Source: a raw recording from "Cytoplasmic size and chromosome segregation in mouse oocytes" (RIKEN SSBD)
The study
The authors artificially halve or double the cytoplasm of mouse oocytes, film them and unmanipulated-size controls through meiosis I, and compare the spindle, which has no centrosomes, and the chromosomes.

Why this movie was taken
It is one recording of many, collected to compare oocytes of different cytoplasmic size. Whether this oocyte was halved, doubled or a control was not recorded. Left panel: confocal fluorescence, a maximum projection of 11 planes 4 µm apart, so depth is lost. The archive names no markers; green (EGFP channel) is probably spindle microtubules and magenta (mCherry channel) probably chromosomes, both inferred. Right panel: transmitted light, middle plane only. The field is 53 µm wide (0.119 µm per pixel in the original), so a whole oocyte may not fit. 200 frames, about 5.03 min apart, 0 to 1000 min; the meiotic stage at time 0 is not recorded. Whole-field jumps are probably the microscope re-centring. Images are smoothed, with gamma 0.8 and fixed contrast; bleaching is uncorrected. 23 frames are missing and appear black. The recording was not chosen for its content and may be uneventful.

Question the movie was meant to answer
How do the spindle and chromosomes behave over time in this oocyte, and does that behaviour depend on cytoplasmic size?

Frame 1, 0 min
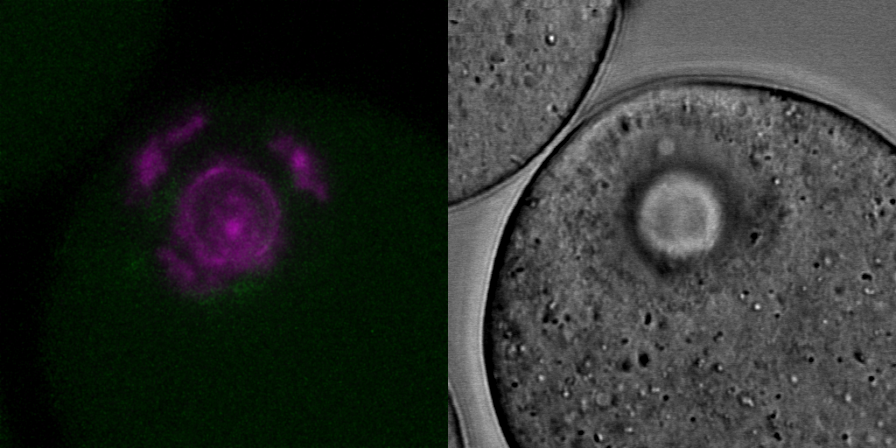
This mouse oocyte is probably still in prophase I arrest or just leaving it. Its large nucleus, the germinal vesicle, still holds a compact nucleolus about 9 µm across, with a small second nucleolus-like body nearby. The chromatin, assuming mCherry marks it, forms a shell around the nucleolus, with separate clumps farther out, probably bivalents near the nuclear envelope. Ring-shaped chromatin like this is typical of fully grown, transcriptionally quiet oocytes competent to resume meiosis. The EGFP signal, probably microtubules, is dim through the cytoplasm and appears weaker between the chromatin clumps, suggesting the envelope still excludes it. Slightly brighter patches beside the nucleus may be early microtubule-organizing centres, but no spindle exists yet.

In mouse oocytes generally, rising Cdk1 activity dissolves the envelope and nucleolus. Many acentriolar organizing centres and chromatin-driven nucleation then build a microtubule ball that becomes bipolar over hours. Bivalents align, the spindle moves to the cortex on actin, and anaphase expels a polar body. The nucleus here already lies off-centre, near the cortex.

The experiment asks whether cytoplasmic volume, which supplies spindle components and dilutes nuclear factors and checkpoint signals, changes spindle assembly and chromosome alignment. The oocyte extends beyond the field, so this frame cannot establish its size class.

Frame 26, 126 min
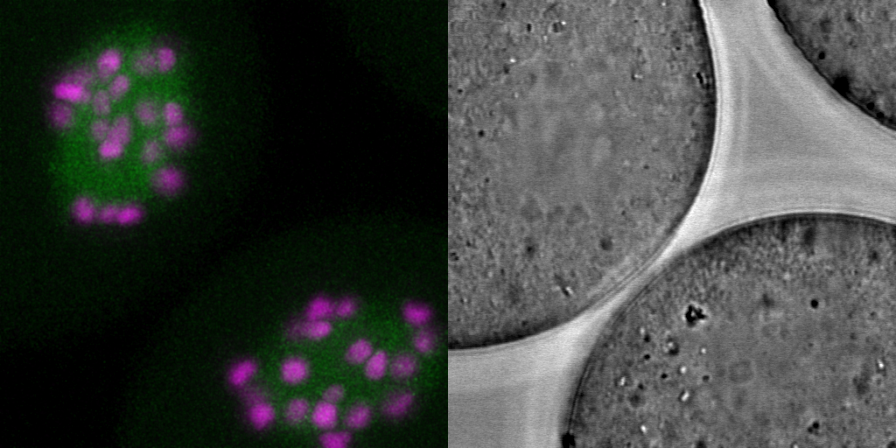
The oocytes in view are now in prometaphase I, each with a microtubule mass that has spread its condensed chromosomes apart. By 20 min the nucleolus had gone and the chromatin had drawn into one irregular cluster, so the envelope had probably just broken down; the first oocyte was therefore leaving arrest, not held in it. Distinct compact bodies, probably bivalents, emerged between 40 and 60 min as condensation continued. By 85 min they were dispersed around a growing EGFP-rich region, which probably reports microtubules nucleated by organizing centres and around chromatin.

Many chromosomes now lie toward the rim with EGFP between them, consistent with the outward transport onto the spindle surface known in mouse oocytes. The upper oocyte's mass is elongated, about 24 by 17 µm, but shows no clear poles or metaphase plate; three chromosomes sit at one end. Granules are sparse around the spindle regions.

The lower oocyte is probably the one seen at the start, because its cluster keeps its outline across the early field jump and it then stays in view; the upper one drifted in at about 95 min. The first oocyte's cytoplasm spans about 59 µm in projection, and its chromosomes sit about 10 µm off-centre. Its size class remains unknown.

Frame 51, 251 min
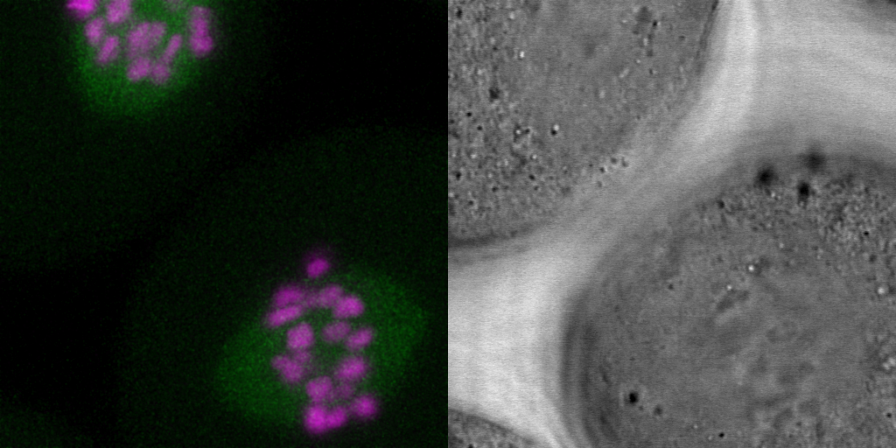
Both oocytes have turned their microtubule masses into bipolar spindles and are gathering chromosomes at the equator, still in prometaphase I. The upper oocyte leads: by 166 min EGFP-rich ends, probably poles, extend beyond its chromosome band. The lower oocyte still had chromosomes ringed around its microtubules at 191 min; its ends became evident by 211 min and its band narrowed by 231 to 251 min. This sequence supports the prometaphase belt described in mouse oocytes, where chromosomes move along the spindle surface before filling a plate. Antiparallel microtubule sliding probably drives pole separation, while organizing centres sort to the ends.

In the upper oocyte, several bivalents look stretched along the spindle axis at 211 and 231 min, suggesting opposing poleward pull, though attachment cannot be resolved. The lower spindle is now about 26 µm long, with a band still about 12 µm deep and one chromosome at its outer edge, so alignment is incomplete. No segregation has occurred; a size effect cannot be judged.

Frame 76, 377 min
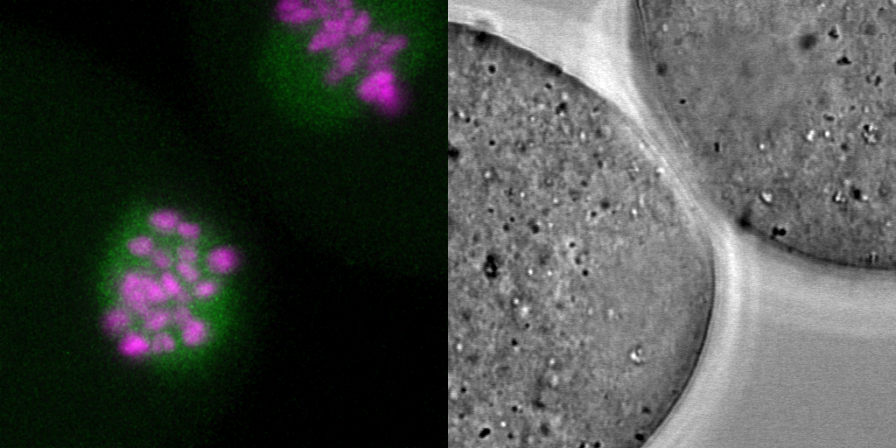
The lower oocyte has drawn its chromosome belt into a near-metaphase plate, correcting stragglers on the way. The belt narrowed by 271 min, but one chromosome lay poleward at 291 min and a group at the plate's edge trailed into one spindle half at 312 and 337 min. By 357 min these had joined the plate on a spindle about 25 µm long, with chromosomes still about 22 µm from the nearest surface in projection. Many bivalents were now stretched to about 7 µm along the axis, consistent with biorientation: opposing kinetochore pulls resisted by chiasmata. Cycles of attachment and release, probably driven by Aurora kinases, would allow such corrections.

After a field jump, this oocyte is probably the upper one at 377 min. The cell now below it is a third oocyte, not the one whose spindle led earlier: that cell was still in view on one side near 290–297 min while this one entered from another. The newcomer's scattered chromosomes may be a plate seen end-on or incomplete alignment.

None in view has entered anaphase. The followed oocyte's cytoplasm spans about 60 µm, against 70–80 µm for intact mouse oocytes (PMC4728387), so it may be halved. No zona pellucida is visible and neighbours touch directly, consistent with manipulation but not proof of a size class.

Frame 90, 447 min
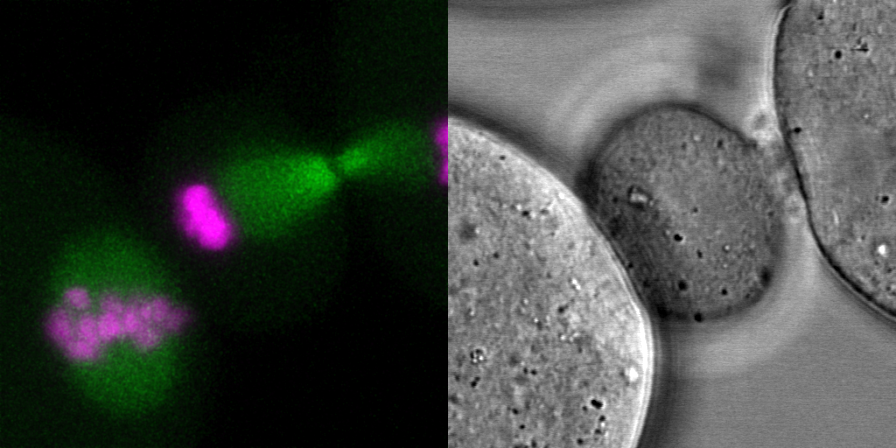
The upper oocyte has divided its homologous chromosomes and is cutting off its first polar body, while its neighbour remains in metaphase I. Before anaphase its spindle probably migrated: the chromosomes came from about 22 µm to 13 µm from the nearest cortex between 362 and 412 min, although rolling of the cell contributes. At 412 min its chromosomes looked finer and more numerous, perhaps the onset of anaphase; two sets stood about 12 µm apart by 417 min and 16 µm by 422 min, with no visible laggards. Such an abrupt split implies that the APC/C had lowered securin and cyclin B, freeing separase to cleave Rec8 cohesin along the arms. The cortex already bulged around one set at 417 min, and that set has since compacted. Midzone microtubules are now pinched to a narrow waist between the cells, consistent with a contractile ring closing on a forming midbody, and the other set lies at least 28 µm away at the edge of view. The polar body spans about 24 µm, large for a mouse oocyte, perhaps because the spindle was long relative to a small cell.

The neighbour's roughly 20 bodies turned edge-on into a plate by 422 min, supporting the end-on reading; whether its spindle rotated or the whole cell rolled is unclear.

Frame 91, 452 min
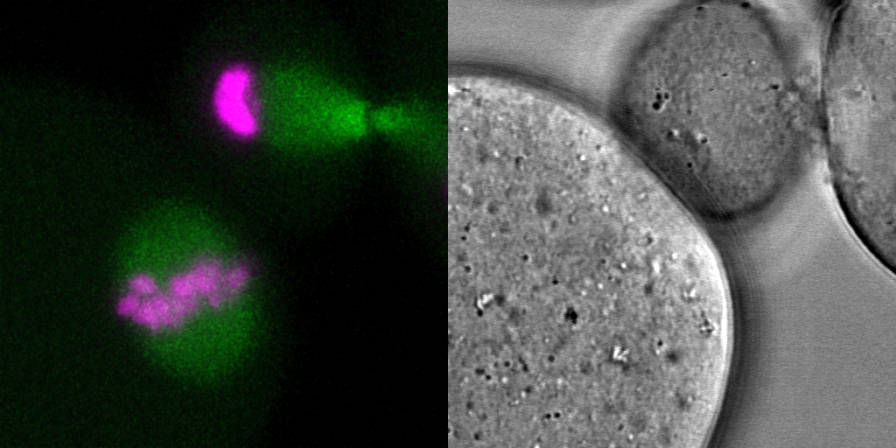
The dividing oocyte is still finishing its first cytokinesis, and its neighbour stays in metaphase I. The retained chromosome set is now out of view, so further separation cannot be judged. The polar body's chromosomes remain about 16 µm from the waist and form one dense crescent, hollow toward the midzone; its edges may be trailing, or the cell may only have turned. The midzone still fans from the waist, crossed by a dark gap already present at 447 min. This is probably the forming midbody, where packed antiparallel overlaps may exclude the EGFP marker. Microtubules still reach both sides, so abscission cannot be called complete.

Besides the field jump, the dividing pair's axis swung roughly 25°, while the neighbour's spindle turned about 10° the opposite way. The cells may be rolling against each other, favouring whole-cell movement over active spindle rotation. The neighbour's plate stays intact but uneven, with no anaphase, so its APC/C is probably not yet fully active.

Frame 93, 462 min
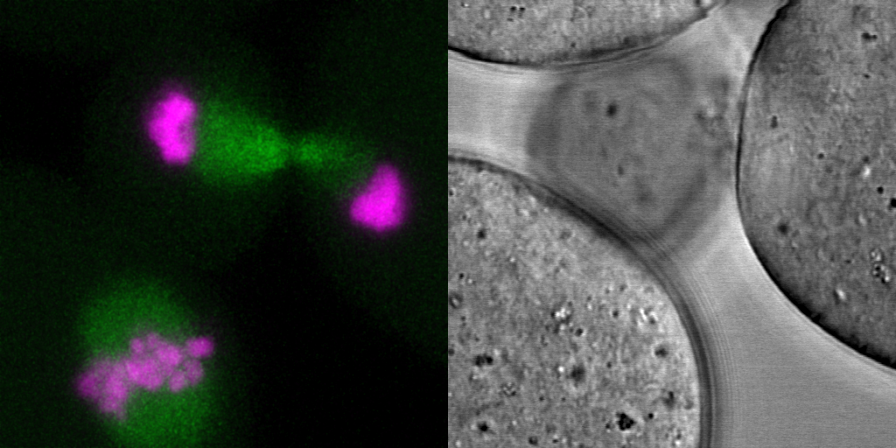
The dividing oocyte is now in late cytokinesis, and its retained chromosome set, back in view, lies about 26 µm from the polar body's set in projection. The sets were about 16 µm apart at 422 min but already at least 28 µm at 447 min and 27 µm at 457 min. Spindle elongation, in which midzone motors slide antiparallel microtubules apart, was therefore probably complete by about 447 min, and the sets are now holding or drawing slightly closer. Both are single compact masses with no visible laggards or bridges, supporting clean homologue segregation, although chromosome number cannot be counted.

The midzone remains continuous with the waist on both sides but is bent there, and its gap is fainter than at 452 min, so abscission is still unproven. The polar body's chromosomes have come from about 16 to 14 µm from the waist; as that cell also blurred in transmitted light, tilt is as likely as midzone shortening. No new meiosis II spindle is evident.

The neighbour stays in metaphase I, its plate still ragged and about 16 µm wide, consistent with continued checkpoint restraint or simply later timing.

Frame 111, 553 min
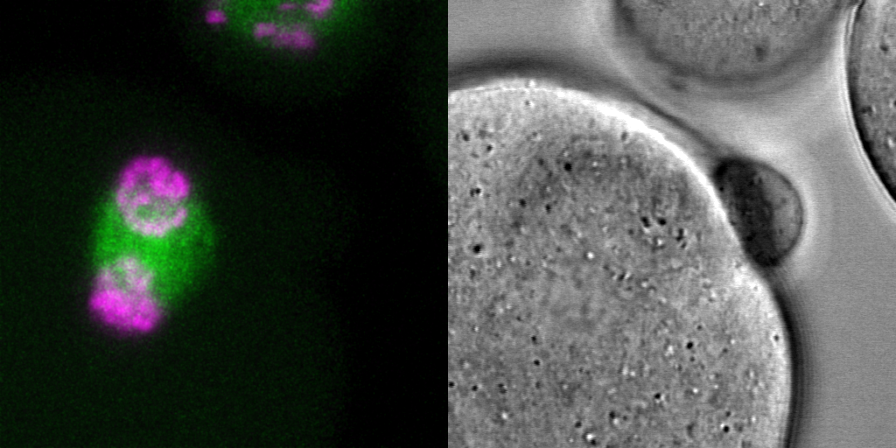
The neighbour has now entered anaphase I, about two hours after the first oocyte. Its roughly 20 bivalents were still spread across an end-on plate at 523 and 538 min. The mass lengthened at 543 min, and by 548 min two ring-like sets stood about 11 µm apart, with EGFP-rich, probably midzone, microtubules between them; at 553 min they are about 12 µm apart. This abrupt split without visible laggards suggests checkpoint release and separase activation, and favours delayed timing over permanent arrest. A small protrusion on the cortex, which appeared as anaphase began at 543–548 min, holds no detectable chromosomes, so it is not evidently a polar body.

The first oocyte's chromosome sets drew together from about 26 to 18 µm between 462 and 493 min as its midzone thinned and nearly vanished, so the spindle had stopped holding them apart and cytokinesis is probably complete. Both sets then loosened into separate bodies by 508 min rather than forming nuclei, consistent with renewed Cdk1 activity. In the large polar body, chromosomes spread over about 17 µm around EGFP signal by 538 min, suggesting meiosis II-like spindle assembly, perhaps sustained by its unusually generous cytoplasm.

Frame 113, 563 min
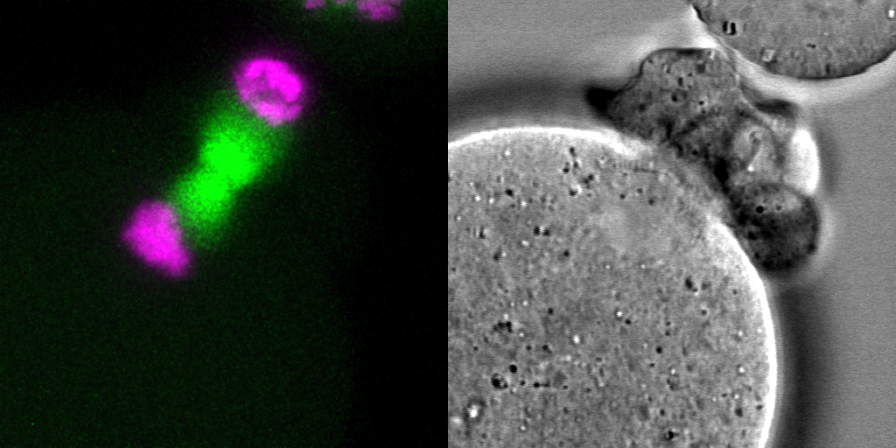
The neighbour has moved rapidly into late anaphase I and is now expelling its polar body, much as the first oocyte did. Its chromosome sets have gone from about 12 to 22 µm apart in 10 min; spindle elongation and a turn toward a side-on view probably both contribute.

The whole spindle has also shifted outward. At 553 min its middle lay about 17 µm beneath the surface along its axis and its outer set about 11 µm beneath; now the middle sits at the oocyte's edge and the outer set lies outside it, in a granular, lobed outgrowth. Tilt could account for part of this, but mouse oocytes are known to propel the spindle into the cortex after anaphase begins, when falling Cdk1 activity triggers formin-driven actin assembly (PMC6168559). Actin is not reported here.

The midzone microtubules have been squeezed from a mass about 14 µm wide to a waist of roughly 5 µm, and are much brighter. This fits a RhoA-driven contractile ring bundling them, plus a side-on view. The lobes probably reflect cortical blebbing under actomyosin tension, so the chromosome-free protrusion at 553 min may have been an early bleb of this process. No laggards or bridges are visible, and the midzone is still continuous, so cytokinesis is incomplete.

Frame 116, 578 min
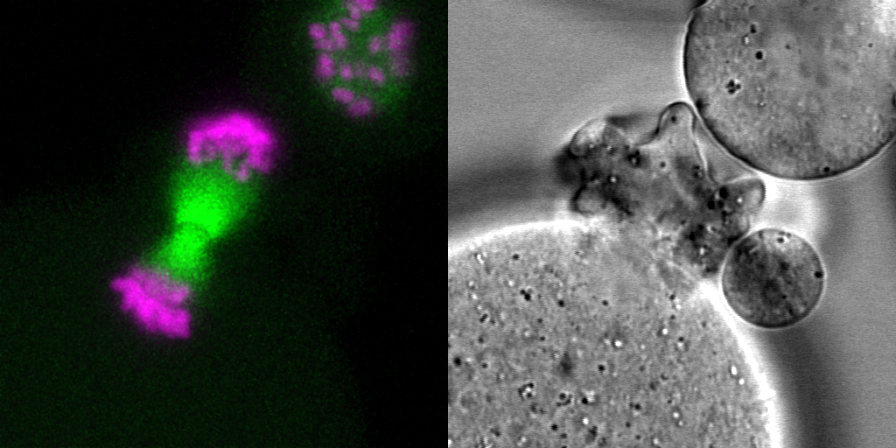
The neighbour has reached late cytokinesis, and its chromosome sets have stopped moving apart for now. They remain about 21–22 µm apart although the cell has turned a further 10° or so, so anaphase B has probably slowed or ended, unless tilt hides further elongation.

The midzone has narrowed only slightly, to a waist about 4 µm wide. A curved dark line, faint at 573 min and clear by 578 min, now crosses it, resembling the first oocyte's presumed midbody. Tightly packed antiparallel overlaps may exclude the EGFP marker there. Microtubules still fan out on both sides, so abscission is not evident.

The polar body's lobes change shape every 5 min, supporting active actomyosin-driven blebbing. A 12 µm sphere beside it holds no detectable chromosomes or microtubules. It is probably the protrusion that arose beside the spindle as anaphase began, now rounded and nearly pinched off, so the cortex has apparently shed a bead of cytoplasm.

Both sets stay condensed without laggards. The cell above, probably the first oocyte's polar body, still has separate chromosomes spread around diffuse EGFP, showing neither a nucleus nor clear spindle poles.

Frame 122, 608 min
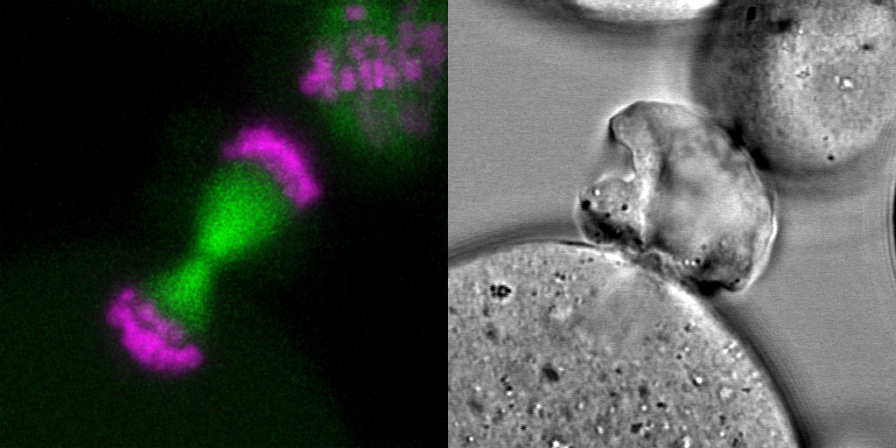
The neighbour is tightening its division bridge while its new polar body rounds up. The midzone waist has narrowed from about 4.3 to 3.1 µm, and EGFP has dimmed on both sides by 608 min, suggesting continued ring constriction and midzone microtubule disassembly. Microtubules still cross the waist, so abscission is not evident, and the dark line is no longer clear.

The chromosome sets have begun to part again: about 21 µm apart at 588 min, 23 µm at 598 min and 26 µm at 608 min, as the axis turned roughly 10°. Rotation probably contributes, but the steady gain suggests that the pause at 563–588 min was not the end of anaphase B. Both sets remain compact, without laggards.

The polar body's lobes have merged into a smoother dome with one remaining fold, consistent with falling cortical tension.

In the cell above, probably the first oocyte's polar body, scattered chromosomes now appear as a band flanked by EGFP. Rolling may simply have revealed this spindle-like arrangement edge-on, but it strengthens the meiosis II-like reading. Dimmer chromosomes beside the band may belong to another cell overlapping it in the projection.

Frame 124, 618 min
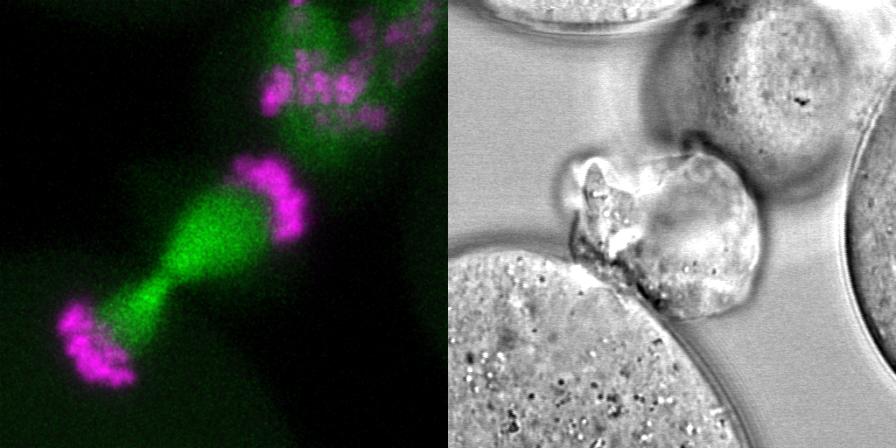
The neighbouring oocyte is still tightening its division bridge without completing abscission. Its midzone waist has narrowed only a little further, to about 2.5 µm, but microtubules still cross it and fan toward both chromosome sets.

The sets now lie about 28 µm apart in projection, up from 26 µm. Motors sliding antiparallel microtubules could still be elongating the midzone, but tilt could account for the whole increase: the axis swung roughly 15°, and the retained set, partly seen as an open ring at 608 min, is now closer to edge-on. Neither set shows laggards or nuclear reformation.

The polar body's main part is rounding, while the fold beside it crumples and reshapes, consistent with continuing cortical contraction and bleb retraction.

In the cell above, the bright chromosome band persists with EGFP on both sides. A second, dimmer group of chromosomes beside it probably belongs to another cell, since a separate bright round body now overlaps this polar body in transmitted light. Flattening the depth places both sets together, so the band itself need not have broken up.

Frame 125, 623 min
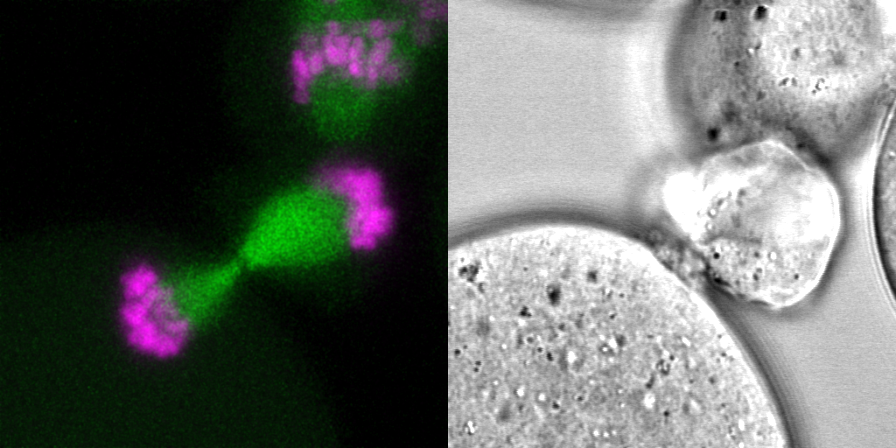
The neighbouring oocyte has pinched its division bridge further, while its chromosome sets have stopped gaining distance. The midzone waist has narrowed to roughly 2 µm, and EGFP now dips at the narrowest point, perhaps a midbody beginning to exclude the marker again. Microtubules still fan from both sides, so abscission cannot be claimed.

The sets remain about 28 µm apart, although the axis turned another 13° or so. This fits the whole pair rolling together with anaphase B slow or paused. The retained set again looks partly like an open ring, however, so tilt could hide a little elongation.

The polar body is rounder, and its crumpled fold now appears as a smoother lobe, consistent with bleb retraction or turning out of focus.

In the cell above, the chromosomes still form a ragged band with EGFP on both sides, as at 608 and 618 min, while the dimmer neighbouring group has moved off with the other overlapping cell. A band lasting at least 15 min supports a spindle-like arrangement, though depth is lost and alignment is incomplete.

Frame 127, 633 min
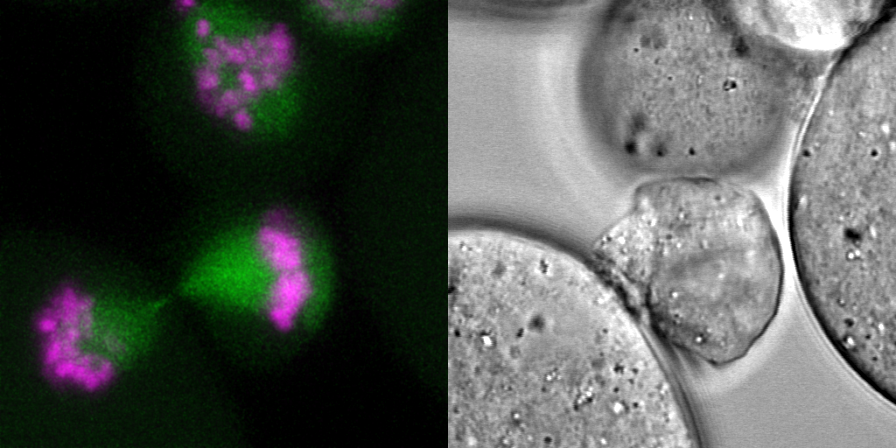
The neighbouring oocyte is close to finishing its bridge. EGFP has thinned at the waist to a faint thread on the oocyte side, with a short gap before the polar body's half. This fits midzone microtubule disassembly around a midbody, but a dim or marker-excluding bridge could look the same, so abscission remains unproven.

The chromosome sets are no longer separating: their projected distance has slipped to about 26 µm, mostly because the polar body's set sits closer to the waist. Tilt or midzone shortening could explain this, and neither suggests continuing anaphase B. The retained set now shows lumpy, partly distinct bodies, perhaps the start of the loosening that the first oocyte's sets showed roughly 85 min after anaphase. Neither set has formed a nucleus. Diffuse EGFP now surrounds the polar body's chromosomes on their outer side too, possibly released tubulin or new microtubules.

In the cell above, the band has opened into a scattered cluster with EGFP on opposite sides, again most simply explained by rolling; stable alignment remains unshown.

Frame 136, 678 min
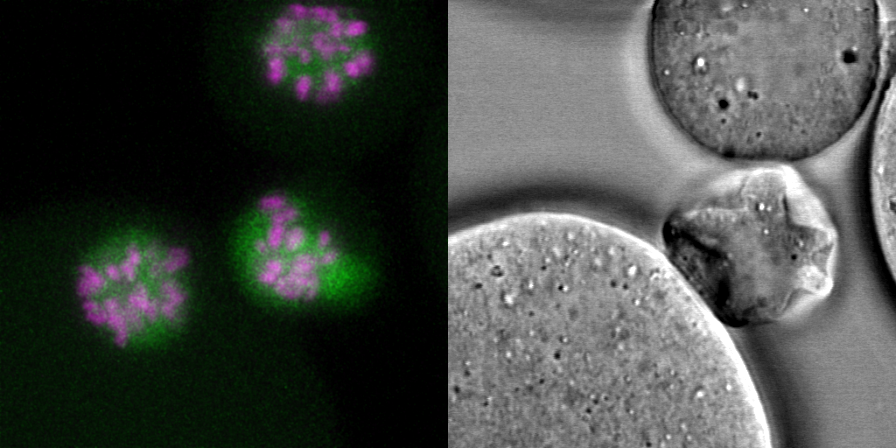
The second-dividing oocyte has passed from meiosis I exit toward meiosis II, and its chromosomes are dispersing rather than forming a nucleus. Its bridge thread is no longer detectable from 643 min, so the midzone has probably disassembled, though membrane abscission is unresolved. The retained crescent opened into a ring by 643 min and into separate bodies by 673–678 min, now about 13 µm across with EGFP between them. This comes about 90–120 min after anaphase, close to the first oocyte's schedule, and fits rebounding Cdk1 activity and new microtubule assembly around chromatin, although no poles are evident.

The polar body's set lagged slightly, staying a thick band until 653 min before scattering. A dense EGFP patch beside it could be a nascent pole or a midzone remnant. Its surface has folded and lobed again, suggesting renewed cortical contraction, so my inference of falling tension was premature.

In the cell above, separate chromosomes hold a similar rosette from 653 to 678 min, supporting a more stable, end-on meiosis II-like plate.

